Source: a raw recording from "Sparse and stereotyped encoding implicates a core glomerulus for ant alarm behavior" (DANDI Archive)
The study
The authors image odour-evoked calcium signals in the antennal lobe, the brain's first smell centre, of living clonal raider ants (Ooceraea biroi). They ask how alarm pheromones are represented across glomeruli and how alike this is between individuals. The collection covers alarm pheromones, general odorants and a paraffin oil control.

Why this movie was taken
It is one trial of the unilateral alarm pheromone set, and was not chosen for what it shows. A worker 92-99 days into adulthood (ObirOrco-QF2, 15xQUAS-GCaMP6s; also ie1-DsRed) received 12% 4-methyl-3-heptanol, an alarm pheromone, from 2.3 to 7.3 s. GCaMP6s in olfactory sensory neuron axons brightens as calcium rises. Right antennal lobe; up is lateral, right is anterior, though the picture may be rotated or mirrored. Left panel: fluorescence, dim planes brightened. Right panel: largest rise among planes over the first two volumes, black 0% or less to white +150%; falls are not shown. Each frame is a maximum projection of 8 of 33 planes, 15 µm apart (35-140 µm deep), so depth is lost. 40 volumes, about 1.2 s apart, 0-47.18 s; 0.385 µm per pixel. Sideways movement was corrected per plane, bleaching was not; movement or depth drift can cause speckle, patches or bright edges at right.

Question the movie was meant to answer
Does fluorescence in the antennal lobe change around the odour, and if so where, when and for how long?

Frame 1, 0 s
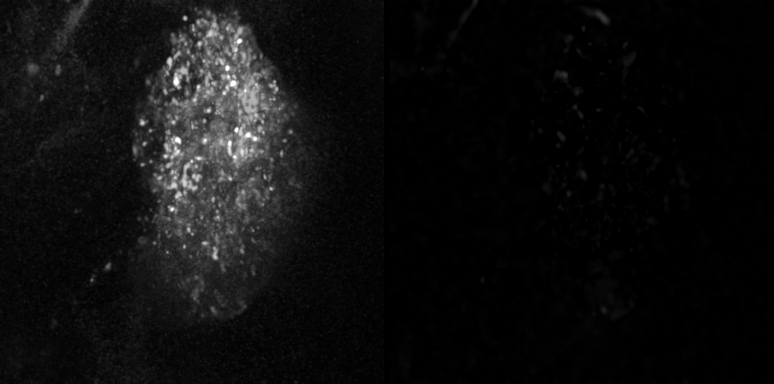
The antennal lobe is at rest before the odour, its sensory axons carrying only baseline calcium. Those axons come from olfactory neurons in the antenna, where odorants open receptor channels built with Orco; spikes then travel to the lobe and calcium enters the terminals. Other work in this ant shows about 500 glomeruli, each probably collecting axons of one receptor type, where the sensory neurons contact projection neurons and local interneurons. GCaMP6s sits only in the Orco-positive sensory axons, so the movie reports input to the lobe, not the output of those partners.

Resting GCaMP6s fills an oval neuropil, with a grainy texture of bright puncta and a few ring-like outlines that may be glomerular borders. The puncta are probably axon varicosities or indicator-rich terminals; their brightness reflects indicator amount as well as calcium, so it does not mark active glomeruli. The rise map is almost empty, with only faint scattered flecks and no glomerulus-sized patch, but this volume helps define the baseline, so a near-zero map is partly built in.

From 2.3 s, 4-methyl-3-heptanol will test whether alarm pheromone recruits a few glomeruli or many, and how long their calcium stays raised.

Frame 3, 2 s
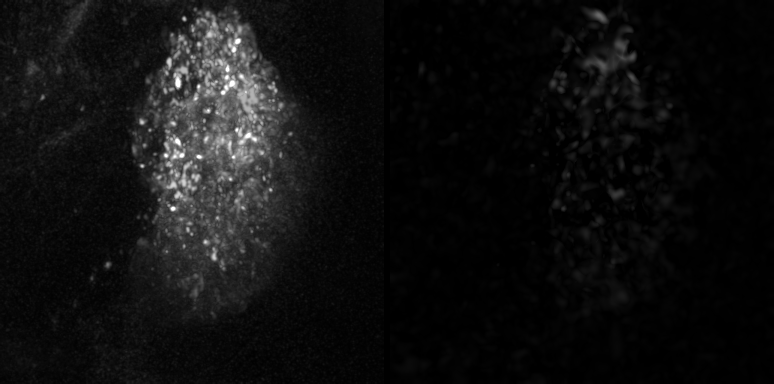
The sensory axons show no clear odour response yet, although this volume begins at about 2.4 s, just after the nominal pheromone onset. Odour still has to reach the antenna, open receptor channels and drive spikes before calcium builds up in the terminals, and GCaMP6s adds its own delay.

The rise map now has weak, broken patches across much of the lobe, strongest near its lateral end. That lateral patch could be the first calcium entry into a few glomeruli, but tissue movement is at least as likely: the ring-like outline in the middle of the lobe has broken up, some puncta have dimmed or disappeared while others have brightened, and streaks outside the lobe have changed too. Together these suggest a small shift in depth. This is also the first volume outside the baseline, so some extra speckle is expected.

If the lateral axons are responding, their patch should grow, fill glomerulus-shaped areas and persist over the next volumes.

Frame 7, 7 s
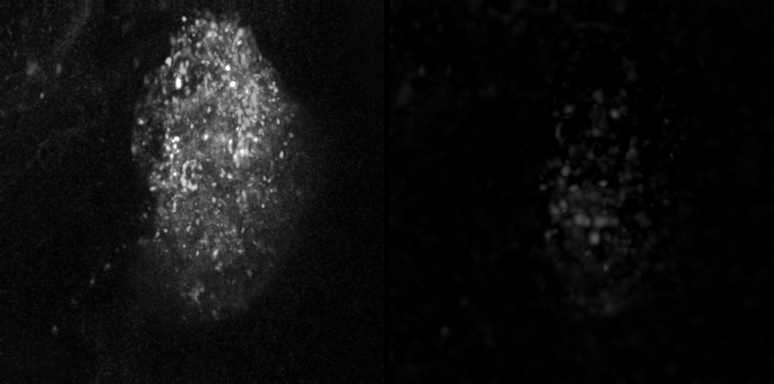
The sensory axons still show no convincing widespread calcium rise during almost the whole pheromone pulse. The lateral patch fails the test set earlier: it breaks up, fades, returns at 6 s in nearly the same shape as at 2 s, and is gone at 7 s. A mid-lobe spot and a cap at the lateral end flare at 4 s only, and a weak medial-edge glow at 5 s only. The ring-like outline mid-lobe is blurred when the mid-lobe and lateral rises are strong and clear at 5 and 7 s, so the tissue is probably moving between a few depths, perhaps with the ant's breathing or muscle contractions.

A better candidate for odour input lies toward the posterior edge, medial of the lobe's centre. One small spot there stays in place from 5 to 7 s despite these shifts, and by 7 s modest rises surround it. These could be terminals of one or a few glomeruli accumulating calcium, but the wider cluster appears as the depth changes again, so its growth is uncertain. If real, it should outlast the next shifts, then fade after odour offset.

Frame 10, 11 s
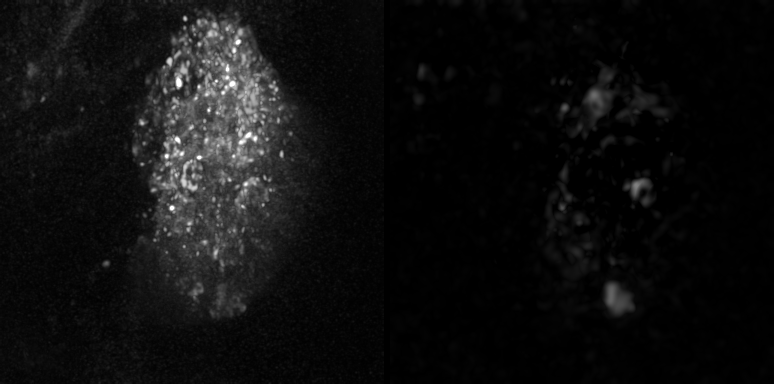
The first convincing odour input has arrived: sensory axons at the medial tip of the lobe gain calcium by 8 s and are still raised at 11 s. This compact patch, about 10 µm across, overlies neuropil that has become nearly half again as bright as at rest, and it survives the depth shift between 10 and 11 s. Probably one or two neighbouring glomeruli are receiving spikes from neurons whose receptors detect 4-methyl-3-heptanol.

The tip only flickered before, no more at 7 s than at 4-5 s, so its calcium rises within about a second of nominal odour offset. Slow odour delivery probably explains the lag; earlier recordings in this ant used the first five volumes as baseline because responses came later (PMC11265976). A response to odour removal is possible. Lasting calcium need not mean lasting spiking, because odour can linger and calcium and GCaMP6s decay slowly.

A second rise appears at 11 s anterior of mid-lobe, around the rim of a rounded outline. Volumes at 1 and 5 s with nearly the same puncta lacked it, so input to a second glomerulus is likely. The renewed lateral patches are probably movement, and the earlier posterior candidate fades with the depth shift.

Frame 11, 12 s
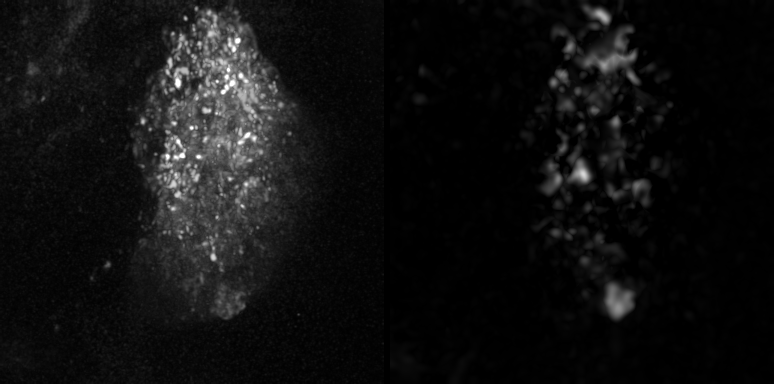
The medial-tip axons still hold raised calcium at 12 s, almost 5 s after nominal odour offset, and their rise is clearly stronger than at 11 s, averaging about 34% against 21%. The patch keeps its place and compact outline while the rest of the lobe is disturbed, and the neuropil beneath it stands out in the raw fluorescence. That strengthens the case for real input to one or two glomeruli, although part of the increase could itself come from a depth change.

The flecks that now spread through the lobe are probably not newly recruited glomeruli. They appear within one volume as the lateral end shifts outward, puncta rearrange and the mid-lobe ring-like outline breaks up. The brightest fleck sits where that outline was, at the spot that flared briefly at 4 s, before any odour response, and the lateral rise is a ragged arc, as expected if the brain moved.

The anterior rise survives this larger shift in place, only slightly dimmer, which supports a second response.

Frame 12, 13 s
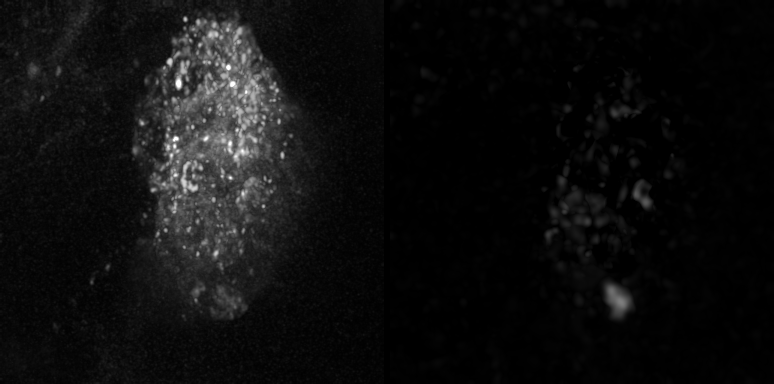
The medial-tip axons still hold raised calcium nearly 6 s after nominal odour offset, weaker than at 12 s but slightly above the 11 s level. Most of the other rises collapse within this one volume: the lateral arc and the bright mid-lobe fleck vanish as the lateral end moves back inward and the ring-like outline reforms. Calcium bound to GCaMP6s would rarely clear so abruptly in so many places, so those flecks were mostly tissue movement. Part of the tip's strengthening at 12 s was probably movement too.

The anterior rise also stays, now as a crescent over a rounded patch of neuropil. Having lasted through both the shift and the return, it is more likely a second responding glomerulus. In hornets, sensory axons enter each glomerulus through its outer rim (PMC5469875), which could explain the shape, but a displaced bright edge could look similar.

Weak rises reappear posteriorly, medial of centre, near the rejected candidate. Their return with this depth still favours movement, though a faint response is possible.

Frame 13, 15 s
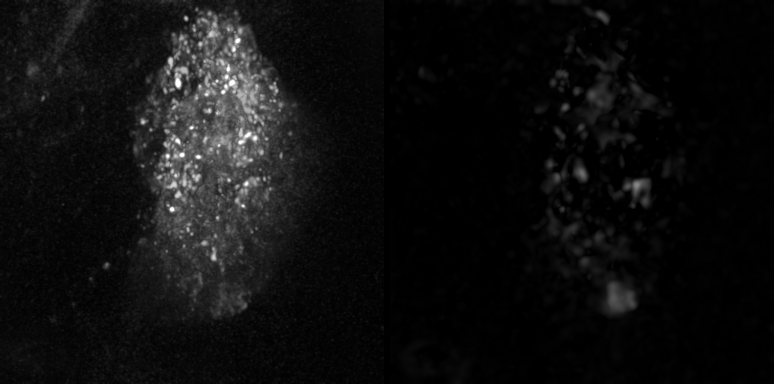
Two groups of sensory axons still hold raised calcium about 7 s after nominal odour offset, while the brain shifts around them again. The medial-tip patch keeps its place but is slightly dimmer and blunter than at 13 s, and the neuropil beneath it is less distinct. Calcium may be starting to clear from these terminals, but one volume taken during a depth change cannot show that.

The anterior rise strengthens, from about 18% to 28% averaged over its area, adding to the case for a second responding glomerulus. Its crescent has become an arch opening medially, so its outline depends partly on the depth sampled and is weak evidence for axons ending in a glomerular rim.

The new lateral patches and the mid-lobe spot are probably movement: the lateral end has shifted outward, the ring-like outline has broken up, and the spot lies where it was, much as at 12 s. The posterior cluster loses its 13 s pattern, which again argues against a sustained response there.

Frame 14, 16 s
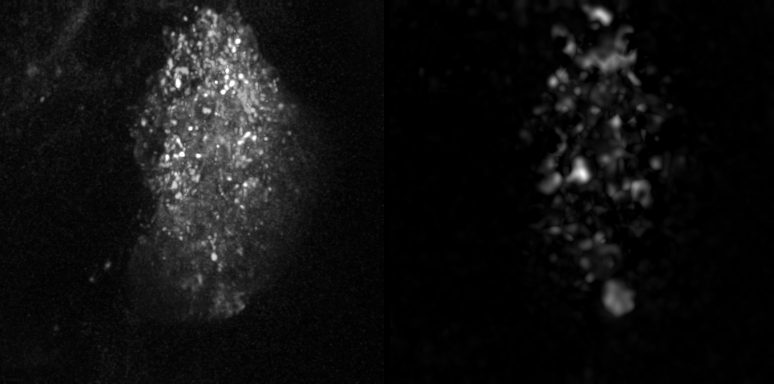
The medial-tip axons still hold raised calcium roughly 9 s after nominal odour offset, and their patch has regained a compact, rounded outline at least as strong as at 15 s. The dimming at 15 s therefore now looks more like depth sampling than the start of calcium clearance. A rise this long fits odour lingering at the antenna or slow clearance from the terminals; axonal calcium alone cannot separate them.

The anterior arch also keeps its place and approximate strength, so a second responding glomerulus remains likely.

The mid-lobe spot is now the brightest rise, but it probably does not mark late recruitment. It strengthens together with a ragged arc near the lateral end and many scattered flecks, while puncta rearrange and the dim medial part of the lobe shows a broader outline: the pattern of a larger depth shift, as at 12 s. A faint rounded rise just lateral of the medial tip appears with the same shift, so it needs to survive the return.

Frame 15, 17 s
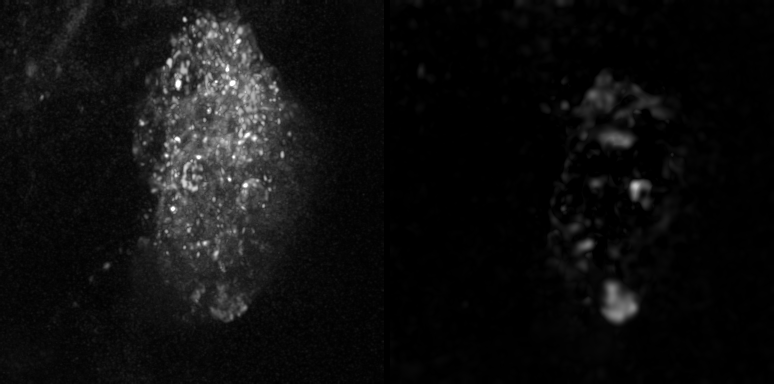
Two groups of sensory axons still hold raised calcium about 10 s after nominal odour offset, and both outlast another return of the brain. The medial-tip rise has grown by about half since 16 s, so calcium in these terminals is still building rather than clearing, although a different depth may add to it. The patch now has a blunt lateral extension, which could be a neighbouring glomerulus or just that depth.

The anterior arch also stays in place and is slightly brighter, over a matching arched outline in the raw fluorescence. Volumes at 1 and 5 s had nearly the same pattern of puncta but no rise here, which supports a second responding glomerulus over displacement of its bright rim.

The bright mid-lobe spot and most scattered flecks vanish as the lateral end moves inward and the ring-like outline reforms, confirming that they were mainly movement. The faint rise just lateral of the medial tip fails its test too. A bar-shaped rise lateral of mid-lobe and a small posterior spot appear. They were absent or weak in the matching early volumes, so movement alone does not easily explain them, but each needs to last before it counts as odour input. A weak lateral cap is less distinct.

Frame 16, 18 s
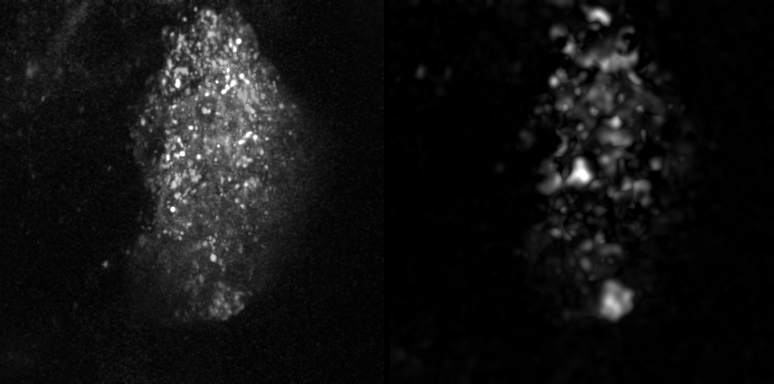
The medial-tip axons reach their strongest calcium rise so far, about 11 s after nominal odour offset: the patch, roughly 14 µm across, averages close to 50%, twice its level at 13 s. Many flecks flare with it, so part of this gain is probably the sampled depth. The patch is rounder, and the blunt lateral extension seen at 17 s no longer stands out, so that gives little support for a neighbouring glomerulus being recruited.

The anterior rise stays in place but dims and breaks into lumps as the arched outline beneath it loses definition. A second responding glomerulus remains likely, but its apparent strength clearly depends on depth, so this dimming does not show calcium clearing.

The brightest rise, mid-lobe, is the spot that also appeared at 4, 12, 15 and 16 s: it returns as the ring-like outline breaks up and the lateral end moves outward. Repeated recruitment in step with movement is unlikely. The bar-shaped rise lateral of mid-lobe survives this shift at least as strong, though it now merges with other flecks, making it a tentative third candidate; the posterior spot loses its form.

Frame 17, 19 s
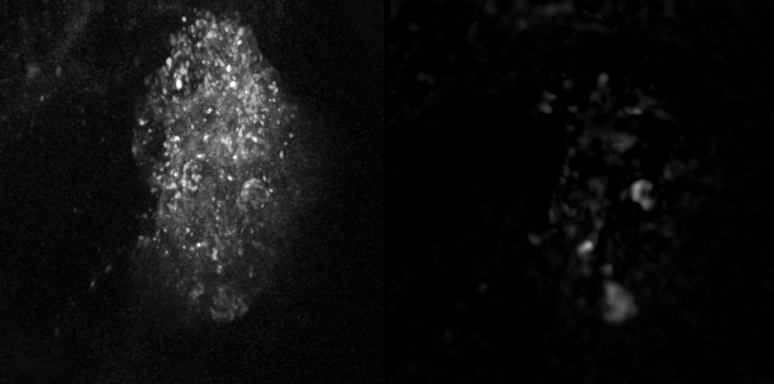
Two groups of sensory axons still hold raised calcium about 12 s after nominal odour offset, now easier to see because most movement-linked rises have gone. The medial-tip patch keeps its place but is about half as strong as at 18 s, back to its 13 s level over similar folds of neuropil. Calcium may be starting to clear from these terminals, but much of the drop coincides with a depth shift, and an earlier dip at 15 s reversed. It needs to continue through the next volumes.

The anterior rise regains a crescent, opening anteriorly, over a rounded, rimmed outline that has reappeared in the raw fluorescence. Its recovery shows that the broken form at 18 s was mainly depth sampling, and a second responding glomerulus remains likely.

The mid-lobe spot, lateral patches and most flecks vanish together, again pointing to movement. The tentative third candidate, lateral of mid-lobe, is reduced to a faint glow, weakening its case. The small posterior spot medial of centre is brighter than at 17 s. A volume with similar puncta at 5 s showed little there, so a response is possible, but at about 6 µm across the spot is nearer a single cluster of terminals than a whole glomerulus.

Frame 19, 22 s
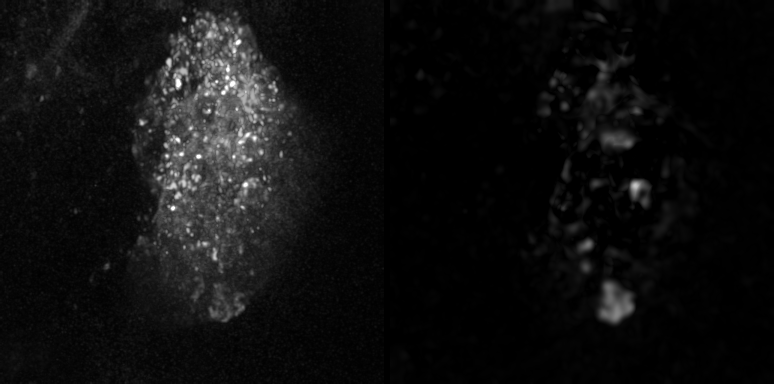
The medial-tip axons still hold raised calcium about 15 s after nominal odour offset. Their patch is weaker still at 21 s, then recovers by 22 s to a broader, brighter form, though short of its 18 s peak, while the folded neuropil beneath it sharpens in the raw fluorescence. The recovery comes as the brain shifts again, with puncta rearranging across the lobe, so a change in sampled depth is likelier than a fresh burst of spikes. The tip seems to be sampled in two alternating views, one dimmer and one brighter, and slow clearance will show only when like is compared with like.

The anterior rise keeps its crescent through 21 s and becomes a compact arch opening medially at 22 s, at similar strength, so the second responding glomerulus remains likely.

The bar lateral of mid-lobe returns with the shift, which makes it hard to separate from movement. The posterior spot is at its brightest at 21 s and survives the shift, though dimmer; that keeps it as a possible faint response, still unproven.

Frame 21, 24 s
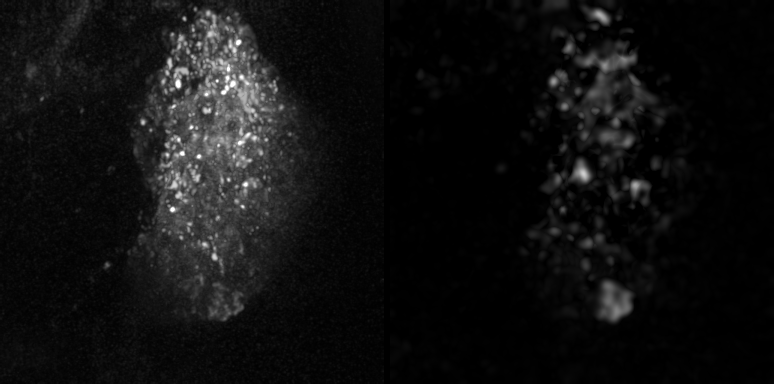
The medial-tip axons still hold raised calcium about 17 s after nominal odour offset, below their 18 s peak but with little loss since 21 s. Their patch dims at 23 s and rebounds at 24 s as the sampled depth shifts, and such a fast dip and recovery is more likely sampling than spiking. Compared over the same folds, the dimmer view at 23 s equals that at 21 s, and the brighter view at 24 s is only slightly weaker than at 22 s. Any clearance over these volumes is therefore slow.

The anterior rise does the opposite, holding a bright crescent at 23 s and shrinking at 24 s. A second responding glomerulus remains likely, with no clear sign of clearing.

The mid-lobe spot and lateral patches return with the 24 s shift, so they remain probable movement. The bar strengthens with the same shift, so it stays doubtful. The posterior spot is clear at 23 s, then breaks into flecks, so it is not independent of depth.

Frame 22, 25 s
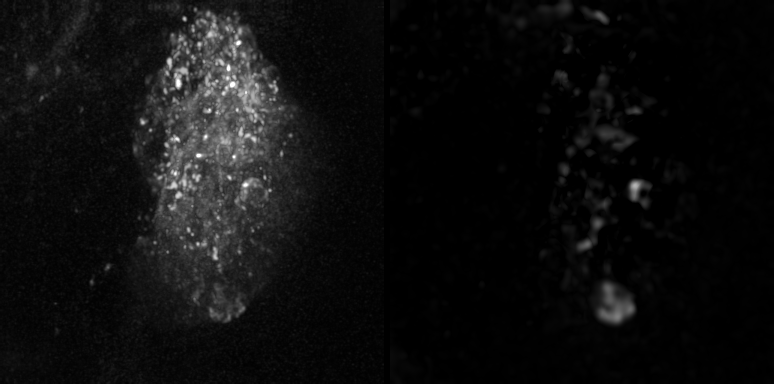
Two groups of sensory axons still hold raised calcium about 18 s after nominal odour offset, and both outlast another return of the brain. The medial-tip patch stays bright and rounded over clear folded neuropil while most movement-linked rises collapse, so it does not share their cause. It is a little weaker than at 24 s and about a sixth weaker than at 22 s, when the same folds were in view. Slow clearance from these terminals is therefore plausible, though the change is still small.

The anterior rise keeps nearly the same arch as at 24 s, and a rounded, rimmed outline becomes clear beneath it in the raw fluorescence. A second responding glomerulus remains likely, though a displaced rim could still exaggerate its strength.

The mid-lobe spot and broad lateral patches vanish or fade within this one volume, again pointing to movement. The bar lateral of mid-lobe survives only as a weak wedge, so it remains a doubtful candidate.

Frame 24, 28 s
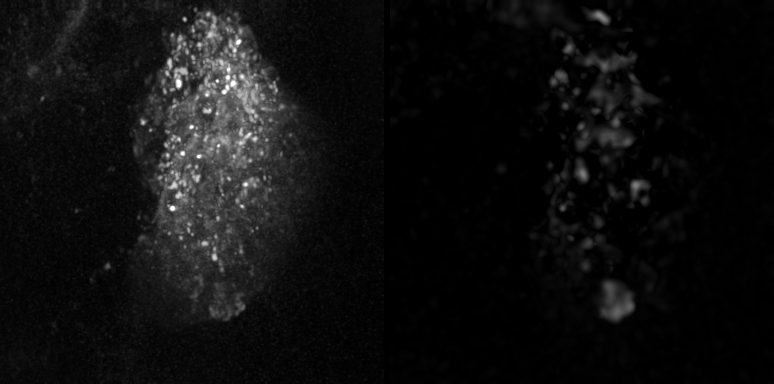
The medial-tip axons still hold raised calcium about 21 s after nominal odour offset, but it is now clearing slowly. Their compact patch weakens a little by 27 s and outlasts a new brain shift at 28 s, only slightly narrower. Over almost the same folds, the rise at 28 s is about a third smaller than at 22 s, and the folds themselves have dimmed by 16% while most of the lobe lost about 3%, so bleaching does not explain it. Fading odour, falling spike rates or calcium removal could each produce this slope.

The anterior arch is steady through 27 s, then dims but keeps its shape at 28 s. Its rim matches the view at 24 s, when the rise was stronger, so this may be the first clearing there too, although the lost definition of the rounded outline leaves room for depth sampling.

The bar lateral of mid-lobe strengthens at 27 s, before most puncta rearrange, and persists at 28 s, so it is more than a passing fleck. It grows together with diffuse lateral rises and merges with them, so slow depth drift still competes with input to one glomerulus. The mid-lobe spot returns at 28 s as the ring-like outline breaks up, again pointing to movement.

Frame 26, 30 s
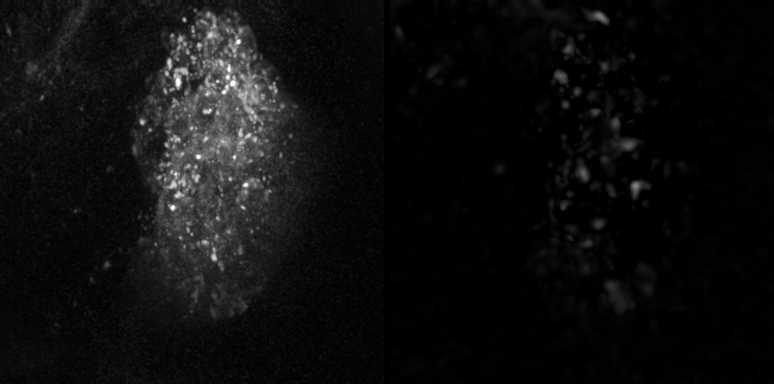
The medial-tip axons keep only a weak calcium rise about 23 s after nominal odour offset. Their compact patch falls by more than half at 29 s and is lower again at 30 s. Part of this is another depth shift, since broad lateral rises collapse in the same volumes and the dimmer view of the folds has returned. But these folds resemble those at 23 s, and they are now 11-18% dimmer while most of the lobe has barely changed, so calcium is probably leaving these terminals as well. A faint glow just anterior of the tip at 30 s is not yet new input.

The anterior arch narrows to a sharp hook at 29 s, no stronger overall than at 28 s and well below its 27 s level, and weakens at 30 s with its rim still in view. A second responding glomerulus remains likely, and its calcium too seems to be declining.

The bar lateral of mid-lobe breaks up, then contracts to a small wedge, weakening it as a candidate.

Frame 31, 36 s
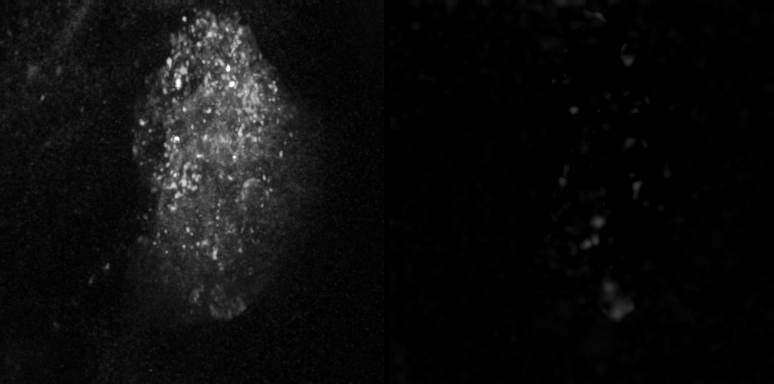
The medial-tip axons still hold slightly raised calcium about 29 s after nominal odour offset, after a real decline. Their patch dips at 34 s but is compact again by 36 s, over clear folded neuropil, when almost every other rise has gone. Those folds look much as they did at 28 s, yet the rise is well under half as strong, and the raw brightness there has dropped by over a quarter while most of the lobe lost about 8%. Between 30 and 35 s, volumes with similar puncta, the patch is level, so a weak tail remains: lingering odour or slow calcium removal would allow this.

The anterior hook weakens by about a third between 30 and 35 s and shrinks to a thin wedge at 36 s although the rimmed outline remains visible. The rim is still in view while its rise fades, so calcium has probably fallen in a second responding glomerulus.

The bright spot just posterior of mid-lobe comes and goes with depth, so it is probably movement. The glow anterior of the tip is absent at 33 and 36 s, which argues against new input.

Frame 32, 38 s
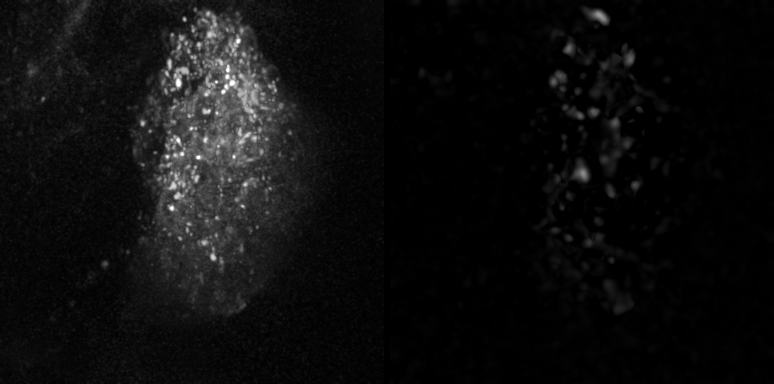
The medial-tip axons keep only a weak calcium rise about 31 s after nominal odour offset. Their patch dims while the folded neuropil beneath it loses its outlines in the raw fluorescence, so another depth shift probably adds to the slow decline. Earlier dips at this tip reversed, and this one also needs to last before it counts as the end.

The anterior rise is down to a small spot, although much of the rim's pattern is still in view. The calcium in this second glomerulus has probably almost returned to its resting level.

Many small rises appear together across the central and lateral lobe as puncta rearrange, the brightest just posterior of mid-lobe. Such scattered gains, about 30 s after the pulse, are unlikely to be late input to many glomeruli and probably mark tissue movement. The posterior spots medial of centre dim but stay near their places, so a faint response there is neither supported nor excluded.

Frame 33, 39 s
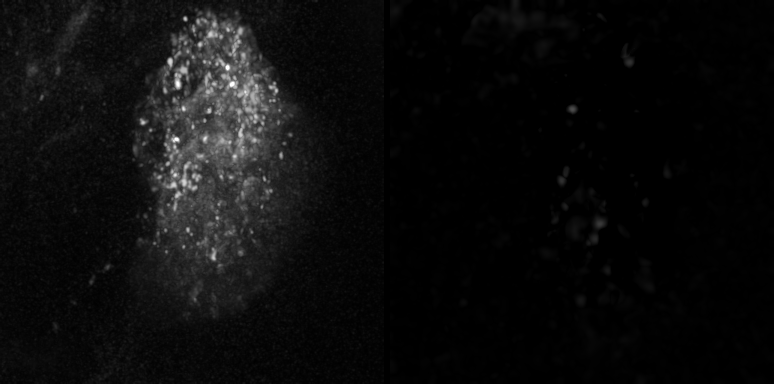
The medial-tip axons show no clear calcium rise at 39 s, about 32 s after nominal odour offset, but the brain has probably moved too much to call this the end of the response. Their remaining patch vanishes as the folded neuropil there gives way to a smoother, rounder, more diffuse medial end. Streaks beyond the posterior edge become clearer at the same time, and faint rises appear outside the lobe, as expected if different tissue has entered the sampled depths. Terminals could clear calcium within a second or so, but a return of the patch with its neuropil would show that they had not.

The anterior rise is also nearly absent, although a rounded, rimmed outline is visible close to its usual place. It has faded over several volumes since 27 s, faster than the general bleaching, as expected if calcium has cleared from a second glomerulus.

The scattered central and lateral rises of 38 s mostly disappear in this single volume, supporting movement over late odour input. The few remaining flecks, mostly medial of mid-lobe, form no glomerulus-sized response.

